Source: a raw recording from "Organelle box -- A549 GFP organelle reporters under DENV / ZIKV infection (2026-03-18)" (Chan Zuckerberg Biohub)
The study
Live human lung adenocarcinoma cells (A549), each well carrying one GFP-tagged organelle marker, were imaged every 6 h on a spinning-disk confocal, either uninfected or after dengue or Zika virus was added. The collection pairs organelle reporters with label-free phase. With this marker there are 8 dengue fields (well C3), 8 Zika fields (D3) and 5 uninfected fields (B3); fields of one well may overlap and are not independent replicates.

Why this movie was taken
It is one dengue field from well C3, not chosen for what it shows. Left: GFP-tagged VPS35, a marker for retromer/endosomes, as a maximum projection that may not span the whole cell depth, shown at gamma 0.7 with fixed contrast; the brightest parts can saturate. Right: label-free phase, one plane. There are only 4 frames, at 0, 6, 12 and 18 h after the first; filming began a few hours after virus was added, dose not given. Scale 0.353 µm per pixel. No channel reports which cells are infected. Cells can move, divide or detach unseen between frames. Bleaching, drift and focus are not corrected.
Question the movie can be used to ask: in a dengue-exposed well, do the VPS35-GFP signal and the cells' number, shape and arrangement change over 18 h, or stay the same?

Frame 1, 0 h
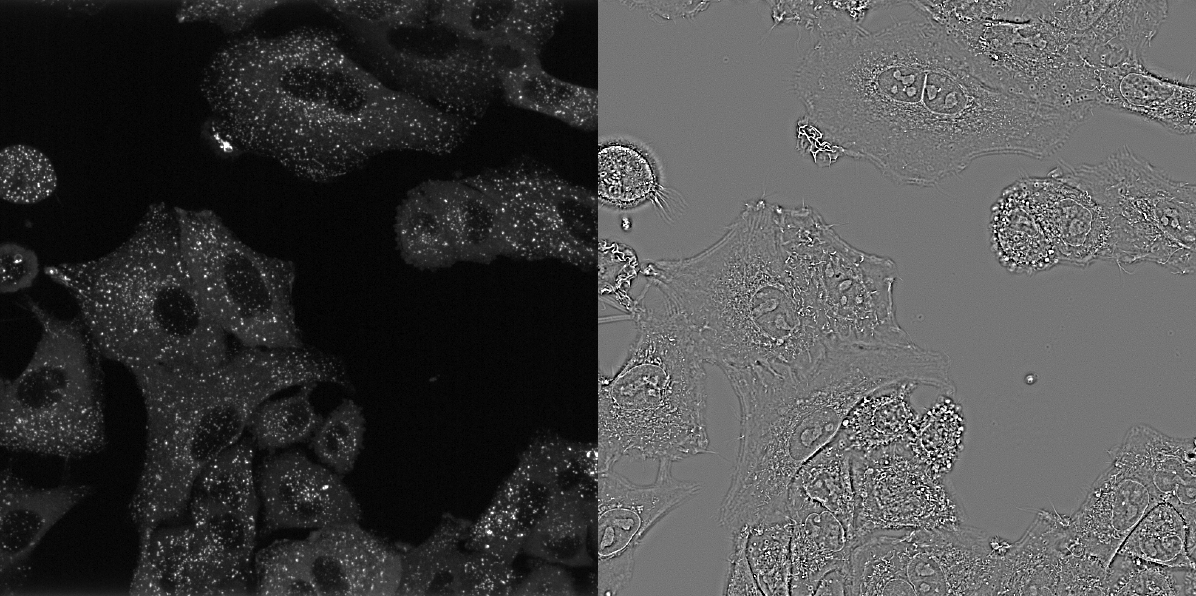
These A549 cells carry a working endosomal sorting system, and VPS35-GFP labels its core. From other work, VPS35 joins VPS26 and VPS29 to form retromer, which cycles between cytosol and endosomal membrane, where Rab7 and SNX3 help recruit it. There it retrieves receptors and transporters from degradation, sending them to the Golgi or cell surface. Dengue virus enters by endocytosis, fuses from acidified endosomes and then replicates on ER membranes, so the question is whether exposure alters the retromer compartment or the cells.

At this point most cells look well spread, with many discrete VPS35 puncta dispersed through the cytoplasm, often denser near the nucleus, over a dim haze that is probably unbound retromer. Nuclei largely exclude the haze; puncta over them probably lie above or below, merged by projection. Expression varies between neighbours. The cells form loose islands with open substrate between them, and one very large cell appears to contain two nuclei pressed together.

A few cells differ: one round cell on retraction fibres has scattered puncta and no clear nucleus, so it may be in mitosis or detaching. A smaller, wrinkled one with bright ring-like VPS35 bodies, and several compact, granular cells, may be stressed. None of this identifies infection, and filming began after virus addition, so this is not an uninfected baseline.

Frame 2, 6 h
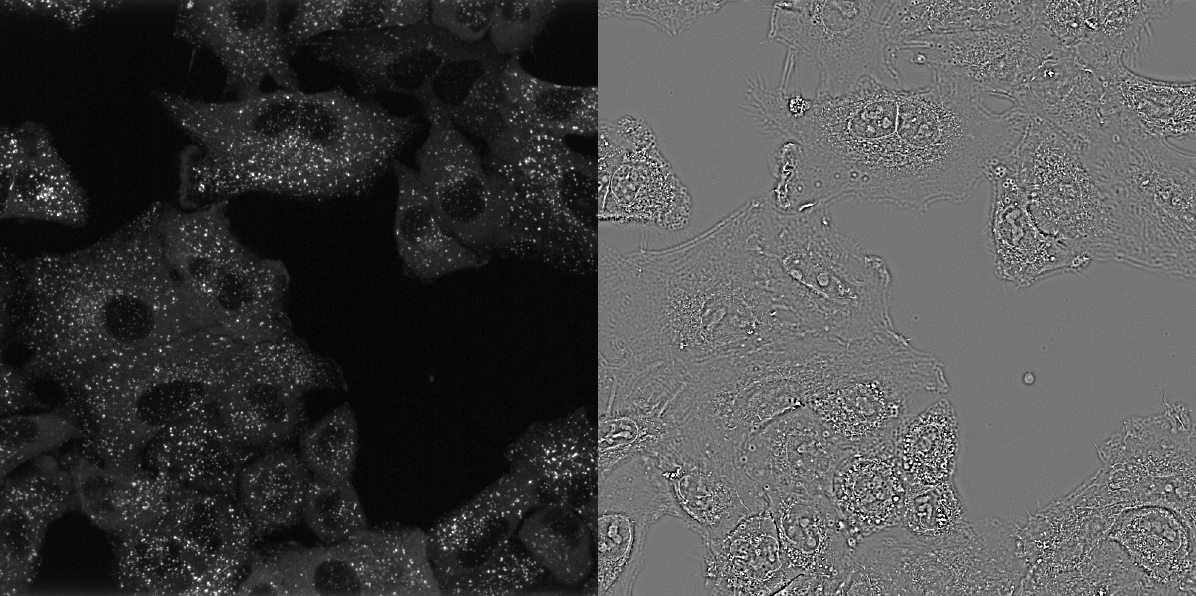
The cells keep crawling and spreading, and the retromer compartment stays intact. The large cell on the left has extended its edge, and with its neighbours it has closed most of the gap beside it. The upper islands have also come together. The binucleate cell has drawn in and still keeps its paired nuclei, with many bright VPS35 puncta; its narrower, probably thicker shape could concentrate signal in the projection.

The round cell has gone, and near its place sits a spread group with a straight internal boundary and bright, partly clustered puncta. Division and re-spreading would explain this and favour mitosis over detachment, but the 6 h gap hides the link. The wrinkled cell with ring-like bodies is no longer visible; it may have detached or moved out of view.

Compact granular cells persist, so granularity alone has not meant rapid death. VPS35 remains punctate and dispersed in most cells, with no shared collapse or loss, and nothing here can be assigned to dengue.

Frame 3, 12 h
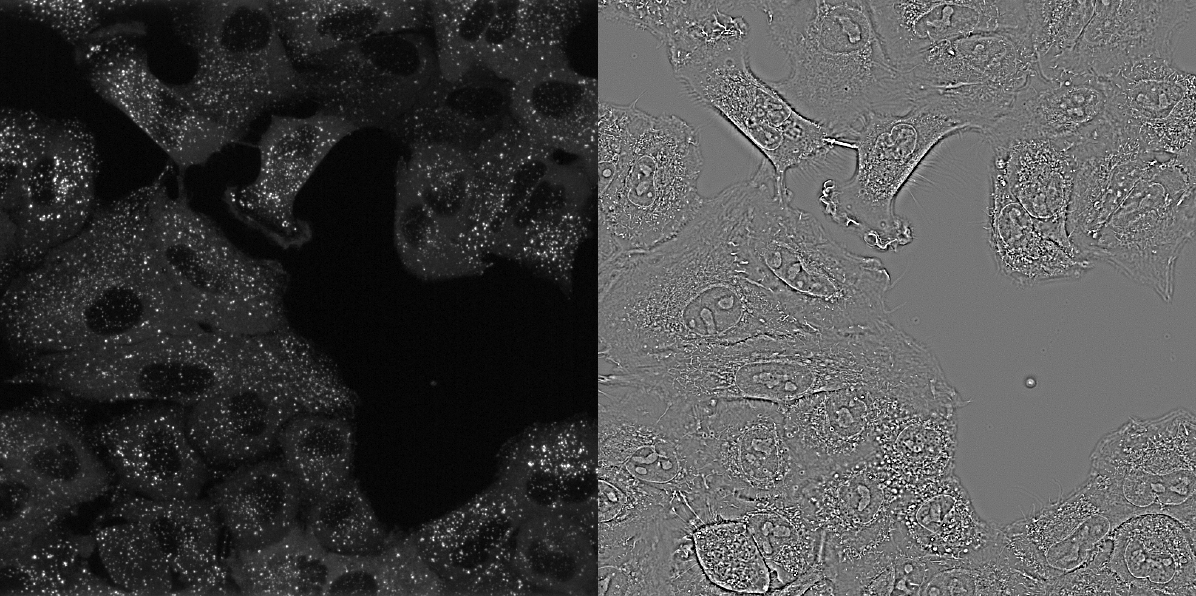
The clearest change is in how the upper cells are arranged: two narrow cells, joined across a gap by a fine strand, now lie where the large cell with paired nuclei had been. The left one holds two rounded nuclear profiles side by side, and the right one has a single kidney-shaped nucleus. The paired-nucleus cell may therefore have narrowed and crept about 50 µm to become the left cell. Alternatively, the pair may have been two close-pressed cells that pulled apart, with a lobed nucleus in the left one; the 6 h gap hides which. The right-hand cell has retraction fibres along the substrate it vacated, and its lower end carries a folded, ruffle-like lamella with VPS35 haze but few puncta, as expected where cytosol enters a thin protrusion that excludes most endosomes.

In the lower island, one cell has newly drawn up into a sharply outlined, granular body. Neither a nuclear outline nor the usual nuclear gap in the VPS35 haze is visible, although neighbouring nuclei exclude the haze strongly. Cytosol seems to fill the whole cell, so its nuclear envelope has probably broken down for mitosis; its retromer puncta remain discrete and scattered.

Elsewhere, the bright cell at the left has spread and the lower island has filled most of its gap. Of the four coarse, granular cells there, about two have flattened while the two facing the clearing stay granular, which argues against progressive death of the group. VPS35 stays punctate in crawling and spread cells, with no shared change attributable to dengue.

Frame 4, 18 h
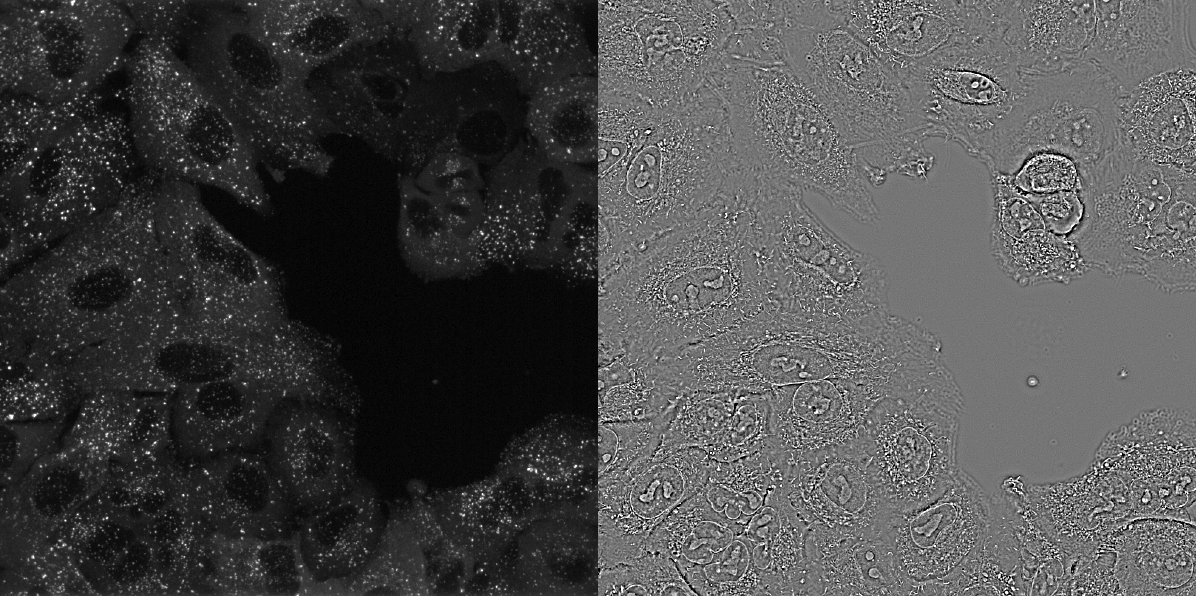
The cells are knitting into a more continuous sheet, and division is adding to it. In the granular group on the right, two rounded, sharply outlined cells now lie side by side along a straight border. Each holds one narrow, bar-shaped nuclear gap, roughly parallel to the other, with VPS35 puncta gathered on both sides of it. A granular cell with one large round nucleus occupied that spot 6 h ago, while its lower neighbour is still there, so these are most likely its daughters in late telophase or just after. Retromer stays punctate in them, drawn in close to the re-forming nuclei.

In the lower island, the cell that had lost its nuclear outline is gone, and two nuclei lie almost touching in its place, with smaller lobed ones beside them. Mitosis and re-spreading would explain the pair, though parentage cannot be traced.

The bright narrow cell has flattened, shows one large round nucleus, and touches its left and lower neighbours; its tip still reaches into open substrate. The other narrow cell has probably drawn back into the upper sheet, where a ruffled lamella remains. Nearby, a slim, sharply outlined body of unclear identity lies in the dim sheet. The main clearing persists, smaller only where its lower corner has filled.

The left cell's dense perinuclear puncta have dispersed as it spread, and some puncta look fainter, which thinning or bleaching could explain. There is no shared retromer collapse or widespread cell loss, but without infection labels this cannot exclude a dengue effect.

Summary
Retromer, marked here by VPS35, cycles between cytosol and endosomes, where it is known to rescue receptors and transporters from degradation. In these A549 cells it stayed largely on dispersed puncta for 18 h while the cells spread, rearranged and divided around it.

At 0 h the cells formed loose islands, with one round, probably mitotic cell and several compact, granular ones. By 6 h the left-hand cells had narrowed the gaps, and a spread pair lay near where the round cell had been. At 12 h two narrow cells lay where the large paired-nucleus cell had been, and a lower-island cell had drawn up and lost its nuclear outline, probably in mitosis. By 18 h two abutting nuclei lay at its place, the bright narrow cell had flattened, and two rounded cells with bar-shaped nuclei, probably new daughters, had replaced one granular cell on the right. The islands became more continuous through spreading, probable division and movement into view, but the main clearing stayed open.

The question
Largely answered for this field. Cells covered about 53, 63, 70 and 77% of it at 0, 6, 12 and 18 h. Visible nuclei rose from roughly 30 to 40 by eye, with crowded and edge nuclei uncertain, and cells can cross the edge. VPS35 changed little: puncta stayed near 10–11 per 100 µm² of cell, the brighter ones fell about 13%, and mean signal per cell area fell about 10%. Three uninfected fields showed the same punctate pattern, gained cover, also contained granular and rounded cells, and lost about 10–16% of mean signal. The small fading is therefore not dengue-specific; bleaching, thinner cells or focus could explain it. Two other fields of the dengue well also stayed punctate, with about 21% fading. With one well per condition, fields that may overlap and infected cells unmarked, a modest dengue effect remains open.

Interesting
1. The lower-left island's edge facing the main clearing moved by only a few micrometres over most of its length in 18 h, while narrower gaps closed and the clearing's lower corner filled. Contact between facing cells may help closure, or these edge cells may be weakly motile. I am confident of the nearly stationary edge, not its cause. Frequent imaging of uninfected and exposed cells, with edge tracking, would test this.

2. In the two rounded cells at 18 h, VPS35 puncta gathered on both sides of each bar-shaped nucleus. In other human cells, RAB5 endosomes cluster at spindle poles as mitosis begins [PMC6163544], so retromer endosomes may likewise be drawn toward microtubule centres and shared between daughters. Confidence is good for division, low for the mechanism. Z-stacks every few minutes with DNA and microtubule markers would test it.

3. Compact, granular cells were conspicuous at 0 and 6 h; about two of the four in the lower island had flattened by 12 h and the rest looked smoother by 18 h. Another granular cell apparently divided. This suggests a viable, reversible state, perhaps delayed spreading or lipid and vesicle storage, and uninfected fields contain similar cells. Confidence is moderate for the group and low for individual cells. Continuous tracking with lipid and lysosome dyes would test it, with viral-antigen staining afterward.

